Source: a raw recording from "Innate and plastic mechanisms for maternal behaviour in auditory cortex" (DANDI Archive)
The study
Isolated mouse pups emit ultrasonic distress calls, and virgin females can learn to retrieve pups while co-housed with a mother and litter. The authors imaged calcium in excitatory or inhibitory neurons of female auditory cortex during pure tones, recorded pup calls and tempo-morphed calls, to ask how much call sensitivity is innate and how pup experience and oxytocin shape it.

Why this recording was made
It is one of many across mice and sounds, not chosen for what it shows, so it may be uneventful. It shows the left auditory cortex in vivo of EV17, a pup-experienced (co-housed) C57BL/6 virgin. Pup calls with changed inter-syllable intervals were played; sound times are not stored, so brightening cannot be tied to a call. One grey two-photon panel shows a calcium indicator (type not recorded) in excitatory neurons; cells brighten as calcium rises with firing. The clip has 232 frames, about 0.26 s apart (59.14 s), from raw frames 480-713 of 1220. A 3-frame (0.8 s) running mean and slight spatial smoothing blur fast events. Contrast is fixed; motion and bleaching are uncorrected. Scale is unknown; the view may be rotated or mirrored.

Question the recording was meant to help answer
Do excitatory neurons in an experienced female change their calcium signal while calls of different tempo are played, and which ones?

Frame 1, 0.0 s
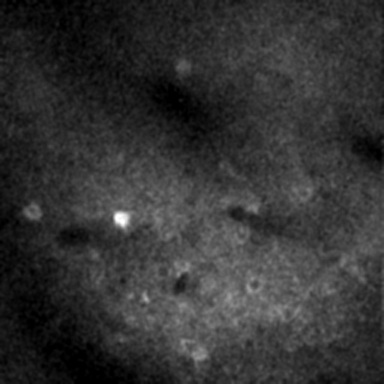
The excitatory neurons here, probably mostly pyramidal cells, belong to the left auditory cortex of a virgin female that has lived with pups. Thalamic and cortical inputs depolarise these cells, local inhibition limits when they fire, and spikes open calcium channels, so the indicator brightens and then fades as calcium is cleared. Work in other mice suggests that pup experience and oxytocin reshape this balance of excitation and inhibition. Playing calls with altered syllable spacing probes how tightly the cells are tuned to call tempo.

At this moment most somata look quiet: they barely stand out from the diffuse glow of surrounding neuropil, the labelled dendrites and axons packed between them. A few show as rings with dark centres, the pattern expected when the indicator fills the cytoplasm but stays out of the nucleus. Dark elongated gaps are probably blood vessels, which carry no indicator and shadow tissue beneath them.

One compact cell beside such a gap far outshines the rest and lacks a dark centre. It may be firing, but it could equally be overloaded with indicator, with signal in its nucleus, as in unhealthy cells; a single frame cannot separate these. Whether it fades or stays bright will help decide.

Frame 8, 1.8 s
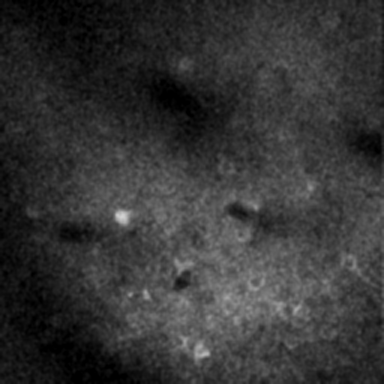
A ring-shaped neuron at the far edge of the field is probably clearing calcium from firing that began before the clip. Its soma is about 1.8 times its resting level at the first frame, then falls quickly and flattens within a second, fading in place like a calcium decay. The surrounding anatomy keeps its contrast: vessel gaps, other rings and the edge neuron with a thin process, probably a dendrite, on the opposite side remain recognisable, so nothing suggests that a different layer of cells has slid into focus. The tissue does shift sideways slightly between about 1 and 2 s, too little to move a soma out of view. Because the onset was missed, partial refocusing cannot be wholly excluded.

The compact bright neuron dims over the same second, from about 1.4 to 1.1 times its later low level, yet stays the brightest cell and lacks a dark nucleus. Calcium clearance after firing fits this, though the cell may also hold unusually much indicator. The neuropil shows no clear shared rise, so there is no sign of a widespread response here.

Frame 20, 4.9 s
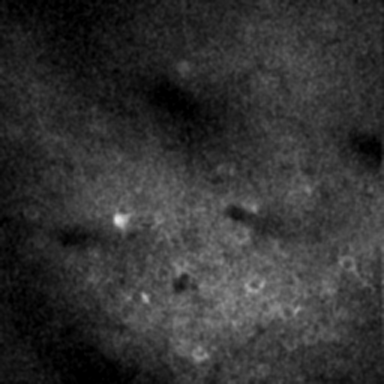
The compact neuron beside the vessel gap now probably fires a burst of spikes: its signal jumps between 2.3 and 2.8 s, stays high at 3.3 s, then fades over the next second and a half. A quick rise followed by slower decay is what calcium entry through spike-opened channels, then pumping and buffering, would produce. Nearby vessel gaps and cells barely change during the jump, so a focus shift explains it poorly. The earlier suspicion of an unhealthy, overfilled cell is therefore weakened: it can apparently still signal, though its missing dark nucleus and high resting brightness remain unusual.

Its neighbours and the neuropil show no matching rise, so this looks like one cell's event rather than a population response; whether a call drove it is unknown. Late in the interval, one ring-shaped soma sharpens while a cell near the field's edge loses its filled look and becomes a ring, and vessel gaps shift slightly, more consistent with tissue drift than firing.

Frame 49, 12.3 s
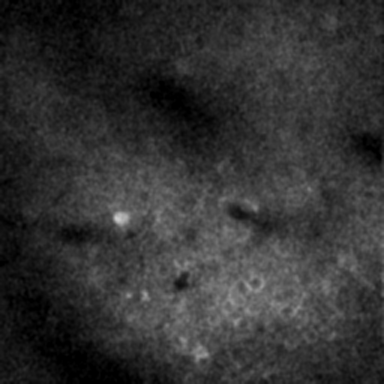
The compact neuron probably fires a second burst. Its signal reaches a low near 7.5 s, begins to rise at 8.2 s, peaks near 9.2 s at about 1.4 times that low, then declines over the next two to three seconds, as expected if spikes admit calcium faster than pumps and buffers remove it. A repeat of the earlier rise and decay further supports a live, signalling cell, although its nucleus still does not show as a dark centre. Two bursts roughly six seconds apart could be spontaneous or sound-driven; without call times, neither can be assigned to tempo.

It is probably not alone. A faint soma in the shadowed tissue beyond the large vessel brightens within half a second from 9.0 s and fades over about two seconds, and another at the field's margin brightens briefly near 10.5 s. Both are dim, so they are less certain than the compact cell. Ring-shaped somata and the edge neuron's process waver in clarity up to 12.3 s, but no more than photon noise and slight sideways movement would produce, so they show neither firing nor a new layer of cells.

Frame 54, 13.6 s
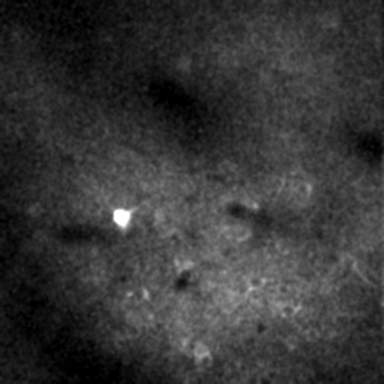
The compact neuron probably starts a third and stronger burst of spikes. Its signal climbs from 12.8 s, then jumps between 13.3 and 13.6 s until the soma saturates the display, so the true peak is hidden. A thin process, probably a dendrite, now stands out from the soma. Calcium may have risen there too, through back-propagating spikes or synaptic input, though indicator already in a thin branch would also become easier to see beside a brighter cell.

The rest of the tissue holds its structure: ring-shaped somata and the edge neuron's process stay in place with contrast that fluctuates only within noise, so the rise does not come from a change of depth. Thin neurites beyond the central vessel gap begin to brighten as well, by about a quarter at 13.6 s, and could carry part of the same local activity, but no other soma rises comparably.

The three rises come roughly five to six seconds apart. That spacing could reflect repeated sounds or spontaneous bursting, and three events without call times cannot tell which.

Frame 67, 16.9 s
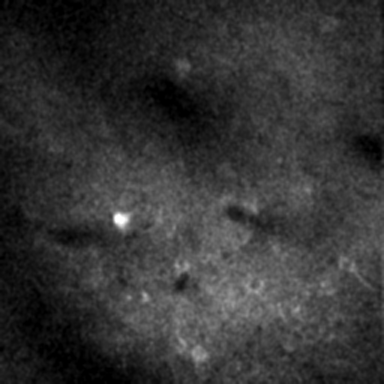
The compact neuron's third burst peaks near 14.1 s, then calcium clears over nearly three seconds. As more of its soma saturates the display, two thin processes, probably dendrites, diverge from it. They fade before the soma: one is lost by 14.6 s and the other is barely traceable by 16.4 s, while the cell body is still very bright. Thin dendrites have much membrane for their volume, so pumps can empty them quickly, but a small signal sinking into the neuropil would look the same. The long decay suggests a larger calcium load than in the earlier events, though saturation hides the peak.

A narrow strip crossing the central vessel gap also brightens, peaking near 14.6 s and splitting the dark gap in two. A labelled dendrite or axon lying over the vessel and filling with calcium would do this, although vessel movement could contribute.

The faint soma beyond the large vessel probably has a small calcium rise of its own: it gains about a third between 15.1 and 15.9 s and fades over the next second while the anatomy is steady. A beaded neurite beside the central gap is briefly visible at the same time. The neuropil shows no clear shared response.

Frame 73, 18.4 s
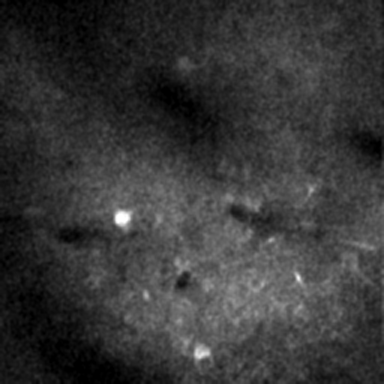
Several thin processes, probably branches of dendrites or axons, light up almost at once at 18.4 s: short streaks beside the central vessel gap and among the ring-shaped somata, plus a longer one near the edge neuron. They were not evident 0.3 s earlier, and the brightest gains about two thirds in that step. Calcium entering during spikes or synaptic input would do this, and their simultaneous onset could mean that some belong to one cell. The tissue also jolts sideways slightly at this moment, so newly exposed processes are not excluded. However, the ring-shaped somata and vessel gaps remain in place and recognisable, which favours calcium over a new depth. If the streaks dim while the anatomy holds still, activity would gain further support.

The soma near the field's lower edge brightens by about a third from 17.4 to 18.4 s, probably a calcium rise. The compact neuron stops fading at 17.2 s and its saturated area grows again by 18.4 s, so a fourth burst is probably starting. The neuropil still shows no clear shared rise.

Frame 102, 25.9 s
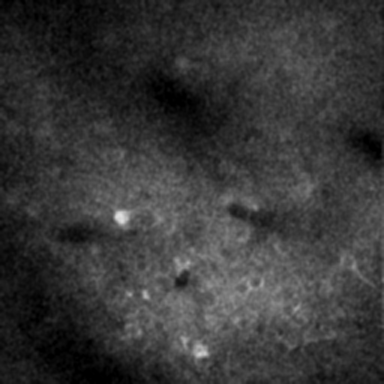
Two more ring-shaped neurons probably fire in turn. A soma on the lower-edge side of the compact neuron doubles its signal between 19.7 and 20.5 s, with its nucleus still dark, and falls back by about 21.5 s. Then the ring at the far edge that faded at the start of the clip reaches nearly two and a half times its resting level by 22.8 s and decays in place over about a second. Each rises alone while nearby vessels and rings keep their form, so spike-driven calcium entry explains them better than refocusing, and the second supports calcium clearance in that cell at the start.

The short streaks peak at 18.9 s, rebound near 20.2 s and are gone by 21.5 s, although the tissue stays in its shifted position until after 22 s. Fading without a return movement favours brief calcium signals in these neurites.

The compact neuron probably keeps adding bursts rather than holding a plateau: its calcium rises at 18.7, 20.2 and 21.5 s, dips between, declines to 23.6 s and rebounds by 24.8 s. Regular spacing is not maintained. The neuropil shows no clear shared response.

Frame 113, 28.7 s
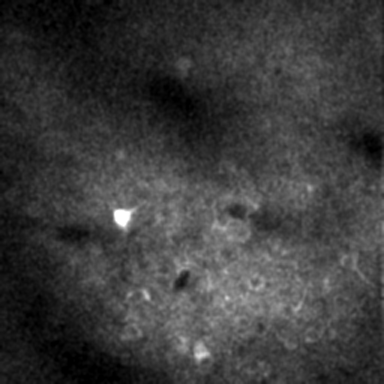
The compact neuron fires another strong burst, and this time much of the network probably joins it. Its soma fades from 25.9 to 28.2 s, nearly back to its lowest level, then jumps from 28.2 to 28.7 s until it saturates, with a short process, probably a dendrite, standing out again. A slow decline followed by a rise within half a second fits pumping and buffering, then spike-driven calcium entry. The low level before the jump suggests that much of the brightness I earlier called resting was calcium left from previous bursts.

About a quarter of a second after the compact cell starts to rise, the neuropil brightens across the field, by about 12% at 28.7 s. The lower-edge soma gains a quarter to a third, and cytoplasm beside the central vessel gap and a small spot in the neuropil begin to rise as well. Neuropil pools signal from many axons and dendrites (PMC5519560), so this is the first sign here of a shared input or network event. A sound could drive it, but so could spontaneous activity. Ring-shaped somata and vessels remain in place, so a depth change is unlikely to be the main cause, though out-of-focus glow also lightens the vessels.

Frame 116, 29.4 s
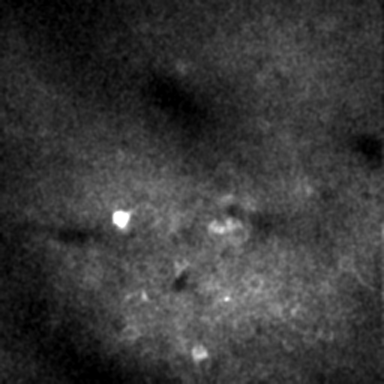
The shared event now peaks: neuropil reaches about 14% above its usual level at 28.9 s and falls nearly back by 29.4 s, while several cell bodies follow. Beside the central vessel gap, cytoplasm doubles its signal by 29.2 s and forms a lobed patch, probably one or two neurons firing. A second soma near the lower edge, faint until now, gains about 60%, its brighter neighbour reaches nearly 1.4 times its low level, and one ring-shaped neuron gains slightly, partly through the neuropil glow. These rises share one time course across separate parts of the field, as expected for common input or recurrent excitation, while other rings and vessel gaps stay recognisable.

A tiny spot farther from the gap nearly doubles by 29.2 s and then dims. It is far smaller than a soma, so it is probably a dendrite seen end-on, a spine or a bouton filling with calcium.

The central gap looks narrower because a thin strip across it brightens, probably a labelled process over the vessel. The compact neuron stays saturated while its process shortens. In other work, sound evokes population responses in mouse auditory cortex (PMC8186908), but without call times this event could equally be spontaneous.

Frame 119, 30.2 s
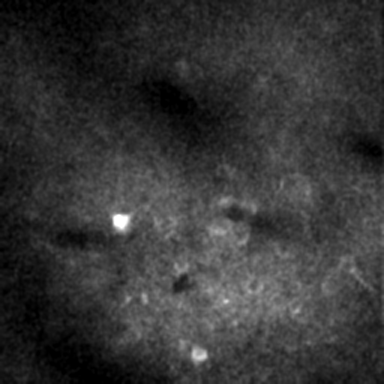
The neurons that took part in the shared event are clearing calcium. The lobed patch beside the central vessel gap loses much of its signal between 29.4 and 29.7 s but remains some 30 to 50% above its earlier level at 30.2 s, so it did not simply slip out of focus. The second lower-edge soma, the tiny spot and the neuropil fall over the same interval, the neuropil first and fully, as expected when brief shared input ends and larger cell bodies empty more slowly. The central gap looks wider again as the bright strip across it fades, which fits a labelled process losing calcium, although vessel movement is not excluded.

The tiny spot loses about half of its extra brightness, then persists weakly, consistent with a small compartment that still holds some calcium.

The compact neuron remains near saturation, but its saturated area shrinks to 30.0 s, as expected if clearance is beginning to outpace calcium entry. The soma near the lower edge stays raised at about 1.3 times its low level.

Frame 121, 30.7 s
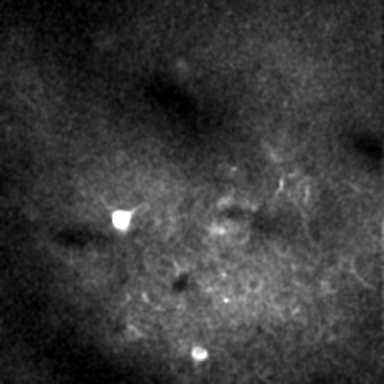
The compact neuron adds more spikes before clearing its last burst, and its neighbours probably reactivate with it. Its saturated soma enlarges at 30.5 s and again at 30.7 s, and two diverging processes, probably dendrites, stand out as they did after the third burst. My suggestion at 30.2 s that clearance was beginning to win therefore held only briefly.

Within the same half second, the lower-edge soma jumps from about 1.3 to 1.6 times its low level and saturates, the second soma near it rises by about a quarter, and the patch beside the central gap and the tiny spot brighten again. Short neurites beyond the central gap light up together, and neuropil rises by about 7%. So many separate sites rising together, with vessels and ring-shaped somata still recognisable, favour a second bout of shared activity over a return to another depth. The neurites may be branches of one strongly active cell or axons bringing input. Some movement may contribute, because the tissue is drifting sideways at this time. Whether a call started this bout is unknown.

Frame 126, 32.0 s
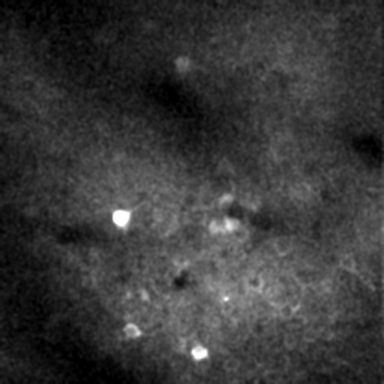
Several neurons reach a calcium peak together in the second shared bout. A vague streak near the lower edge fills out into a soma with a dark nucleus, doubling its resting signal by 31.7 s. The brighter lower-edge soma reaches almost 1.8 times its low level and saturates. The patch beside the central gap becomes two-lobed and again doubles, probably two neurons or two parts of one, and the soma beyond the large vessel gains about a third by 32.0 s. The indicator fills cytoplasm and spares the nucleus in the streak-like soma, as in a healthy cell.

The neurites beyond the central gap peak near 30.7 s and fade by 31.7 s, before the somata, as small compartments emptied quickly would. The surrounding rings and vessels do not reorganise, so these staggered peaks fit spiking and clearance better than the tissue sliding between layers, and they support firing in the patch at 29.4 s too.

The compact neuron stays saturated while its soma shrinks slightly and its processes fade one after the other, consistent with calcium clearance. The neuropil remains modestly raised until about 31.2 s, then settles.

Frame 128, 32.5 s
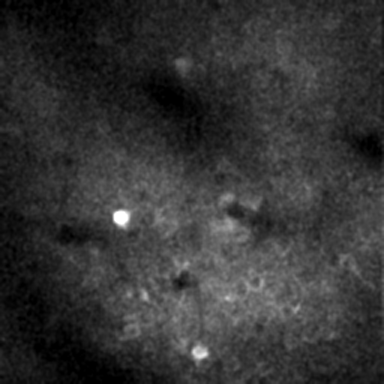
The shared bout ends and its participants clear calcium together. Between 32.0 and 32.5 s the two-lobed patch beside the central gap, the tiny spot, the ring-shaped soma near the lower edge and its brighter neighbour all lose a third or more of their extra signal. They fall at similar times because they were active together, and faster than the compact neuron because their calcium load was probably smaller or its indicator buffers more calcium. Static rings and vessels match their usual appearance unusually well at 32.5 s, which argues against a change of depth as the cause.

A thin dark line, probably a capillary, is faintly traceable at 32.5 s between the small vessel gap and the lower-edge soma. It contains no indicator, so it may show better as the surrounding glow changes or as the tissue moves slightly, and it does not by itself explain the fading of cells elsewhere.

The lower-edge soma hints at a darker centre as it dims, suggesting that its nucleus does exclude indicator. The compact neuron stays saturated while its last visible process fades, so calcium clearance there remains largely hidden.

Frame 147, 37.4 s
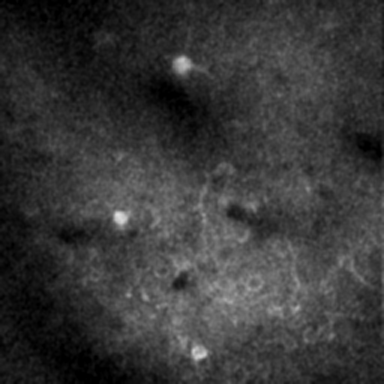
The faint soma beyond the large vessel now probably fires a burst. It stays dim from 33.3 to 36.1 s, starts to rise at 36.4 s and more than doubles by 37.4 s, well beyond its small earlier rises, and a short process, probably a dendrite, lights up from it. Spike-driven calcium entry would explain such a jump. The main vessel gaps and the edge neuron's process hold the same form over that step, so refocusing explains it poorly; a slow decay in place would strengthen the case.

Two long, thin neurites, one beaded, also appear by 37.4 s, beside the central gap and among the ring-shaped cells. The beaded one was briefly visible at 15.6 to 15.9 s, when the same soma had a small rise, so the two may share input or even belong to one cell; that link is a guess. A ring-shaped soma near the central gap brightens too, probably a small calcium rise.

The compact neuron does not join in: it drops out of saturation and dims over about five seconds, with one slight rebound near 34.6 s, as expected for slow clearance with little new spiking. Nearby neuropil brightens modestly, so any response remains fairly local.

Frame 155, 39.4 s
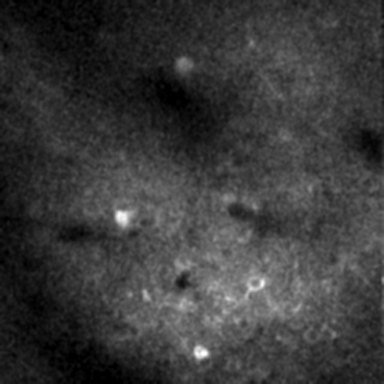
A ring-shaped neuron now fires as another network-wide rise begins. Its outline is steady until 38.9 s, then its rim gains about 40% by 39.4 s around a still-dark nucleus, and a process, probably a dendrite, lights up from it. Calcium entry into cytoplasm would do this. The neuropil, flat until 38.9 s, is about 11% above its usual level by 39.4 s. The lower-edge soma and several small spots across the field, probably neurites or faint cells, rise in step, so common input or spreading recurrent excitation is more likely than one cell firing alone. Vessels and rings stay recognisable, and no sudden movement accompanies the rise.

Just before, activity was staggered. The soma beyond the large vessel peaks at 37.6 s and fades steadily, losing its process first, which supports the burst suggested at 37.4 s. The compact neuron, which I said did not join in, rises from 37.6 s to a peak at 38.4 s and then fades, and the tiny spot in the neuropil flashes near 37.9 s.

The long neurites are largely lost by 38.4 s while the anatomy holds, so they too were probably brief calcium signals.

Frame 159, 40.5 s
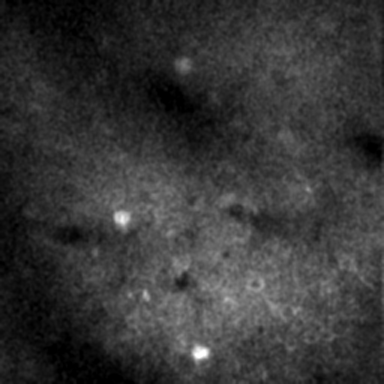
The network-wide rise peaks and clears within about a second. Neuropil reaches nearly 13% above its usual level at 39.7 s and is close to normal by 40.5 s. The ring-shaped neuron peaks at the same moment, at about 1.5 times its resting level, then dims until it nearly matches the neuropil at 40.5 s while its dark nucleus stays in place. This supports the firing suggested at 39.4 s. Its process disappears by 40.2 s, ahead of the soma. Clearance within a second would fit a smaller calcium load than the compact neuron's.

The tiny spot flashes again from 39.4 to 39.9 s, and small spots or faint cells elsewhere peak between 39.7 and 39.9 s and fade with the neuropil. They may be spines, boutons, dendrites or dim somata sharing the same input.

The lower-edge soma fires too: it rises from about 1.35 to 1.7 times its low level by 40.2 s, slightly after the others, and stays high. The compact neuron and the soma beyond the large vessel only continue to dim. Shared input therefore recruits some neurons and not others; whether a call provided it is unknown.

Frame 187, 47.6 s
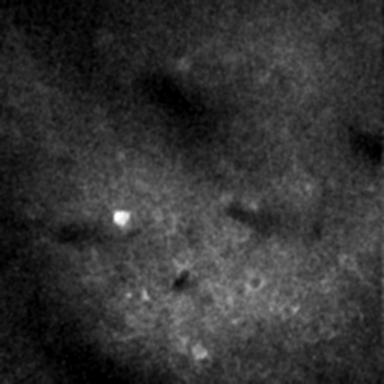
After the shared rise, cells return to separate activity. The compact neuron dims to a low point at 45.6 s, then jumps between 45.8 and 46.3 s and stays high at 47.6 s. The neighbouring vessel gaps keep nearly the same form across that jump, so a new burst of spikes explains it better than refocusing. A faint soma beside the large vessel rises by about two thirds at nearly the same time, peaking at 46.3 to 46.6 s, so the compact cell may not fire alone.

Other neurons fire at other moments. Cytoplasm beside the central gap gains about 60% by 42.8 s and is back near rest by 44.0 s, probably a brief firing event in one of the cells active earlier. A dim soma at the field's margin rises within half a second to a peak near 45 s and decays over two to three seconds.

The lower-edge soma falls out of saturation and dims to about 44 s, recovers slightly from 45 to 46.6 s, probably with a few added spikes, then declines to its low level by 47.6 s. The soma beyond the large vessel fades almost into the neuropil, which shows no shared rise.

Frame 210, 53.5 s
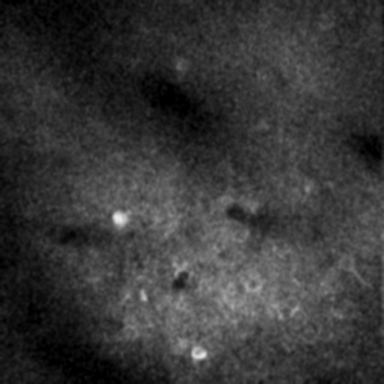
The compact neuron fires repeatedly and then clears calcium, while the lower-edge soma starts a new burst. The compact cell's signal is not a plateau: it rises at 48.4 s, again near 50 s and once more at 52.7 s, dimming between, and falls by 53.5 s. Repeated bursts within a few seconds, each added before calcium has cleared, would keep the soma bright in this way.

Another neuron fires on its own: a faint soma in the shadowed tissue to one side of the large vessel, inconspicuous until now, gains about three quarters between 49.7 and 50.4 s and loses most of it within a second, while vessels and rings hold still.

The lower-edge soma stays at its low level from about 50 to 53 s, then its rim brightens by about 30% by 53.5 s around a darker, off-centre region that is probably the nucleus. Calcium entering cytoplasm would do this; a slow decay in place would favour firing. Calling this soma "filled" was too simple, since its nucleus seems to exclude the indicator, as in a healthy cell. The second soma near the lower edge begins to rise with it. The neuropil shows no shared rise.

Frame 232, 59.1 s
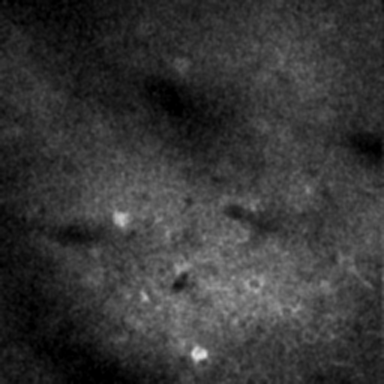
Two lower-edge neurons peak together, then the compact neuron fires, then one of the pair fires again. The brighter lower-edge soma and the second soma near it both peak at about 54.0 s, at 1.5 and 1.8 times their low levels. The second fades within a second and the brighter one more slowly, reaching a faint ring near 57 s, and this decay in place supports its burst at 53.5 s. These two cells also rose together near 29 and 31.5 s, so they may share input. The brighter soma then rises again from 58.6 to 59.1 s, probably with new calcium entry.

The compact cell clears calcium until 55.6 s, jumps to near saturation with a short process by 56.3 s, then fades until the end. A strip across the central vessel gap brightens with that jump, as in some of its earlier bursts, and again near 57.8 s; it may be a labelled process over the vessel.

The ring-shaped neuron changes only modestly and neuropil shows no clear shared rise here. Over this minute, neurons signal partly alone and partly in brief shared bouts. Without call times, neither call responsiveness nor tempo preference can be assigned to them.

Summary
Excitatory neurons combine thalamic and cortical input, and inhibition limits when they spike. Spikes admit calcium quickly; buffers and pumps clear it more slowly. Here about ten cells or cell clusters changed their calcium signal, some alone and some in brief shared bouts.

The compact neuron beside a vessel fired repeatedly, peaking near 2.8, 9.2, 14.1, 18.7, 21.5, 29, 31, 38.4, 46.3, 48.4, 50, 52.7 and 56.3 s. Other cells fired less often: the far-edge ring (fading at the start, 22.8 s), a soma near the compact cell (20.5 s), the soma beyond the large vessel (37.6 s, with small rises at 15.9 and 32.0 s), a ring-shaped neuron (39.7 s), and faint somata near the large vessel or margin (9.5, 45, 46.3 and 50.4 s).

Two field-wide rises stand out. Neuropil rose about 14% at 28.9 s and 13% at 39.7 s, with several somata and small processes. A further bout at 30.5–32 s involved the compact cell, both lower-edge somata and cells beside the central gap, with a smaller neuropil rise. The tissue moved sideways by only a fraction of a soma, and its static structure stayed constant, so changing depth explains little of this.

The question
Partly. Some excitatory neurons in this experienced female do change their calcium signal during the playback recording, but the movie cannot say whether calls or their tempo caused it.

The strongest evidence comes from the compact neuron, the soma beyond the large vessel (36.4–43 s), the far-edge ring (22.0–23.8 s), the soma near the compact cell (19.7–21.5 s), the ring-shaped neuron (38.9–40.5 s) and the two lower-edge somata (28.7–32.5 and 53.2–55 s), which rose in place and decayed while rings and vessels held still. Faint somata are less certain, and most other visible cells showed no secure transient. Brief shared bouts are what sound could produce, but auditory cortex can also be active as a population spontaneously. Without sound times, silent baselines, repeated trials or an inexperienced female, call sensitivity and experience effects cannot be assigned.

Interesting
1. The compact neuron bursts repeatedly yet shows no clear dark nucleus. It could be intrinsically excitable, strongly driven, or altered by indicator in its nucleus; in other work nucleus-filled neurons become less responsive (PMC9699699), which this lively cell does not obviously fit. I am fairly confident of the bursts, not their cause. A depth stack, a nuclear marker, silent recordings and cell-attached electrophysiology would separate these.

2. Calcium clears at different rates: the ring-shaped neuron and the soma near the compact cell lose half their signal in about half a second, the soma beyond the large vessel in 1.3 s, and the compact neuron's third burst in nearly 3 s. This could reflect spike number, continued spiking, buffering by the indicator, or cell type. Confidence is moderate for the difference and low for the cause, since saturation and the 0.8 s averaging distort decays. Unsaturated imaging with simultaneous spike recording would test it.

3. Somata and neuropil rise together at 28.9 and 39.7 s, yet different cells take part: the compact cell and the patch beside the central gap in the first, the ring-shaped neuron in the second, the lower-edge soma in both. This may be shared sound, a change of brain state or spontaneous network activity recruiting different ensembles. I am fairly confident of the shared rises; their cause is unknown. Repeated trials with sound times and pupil or movement tracking, compared with time-shuffled data, would show whether each ensemble recurs with a given call tempo.

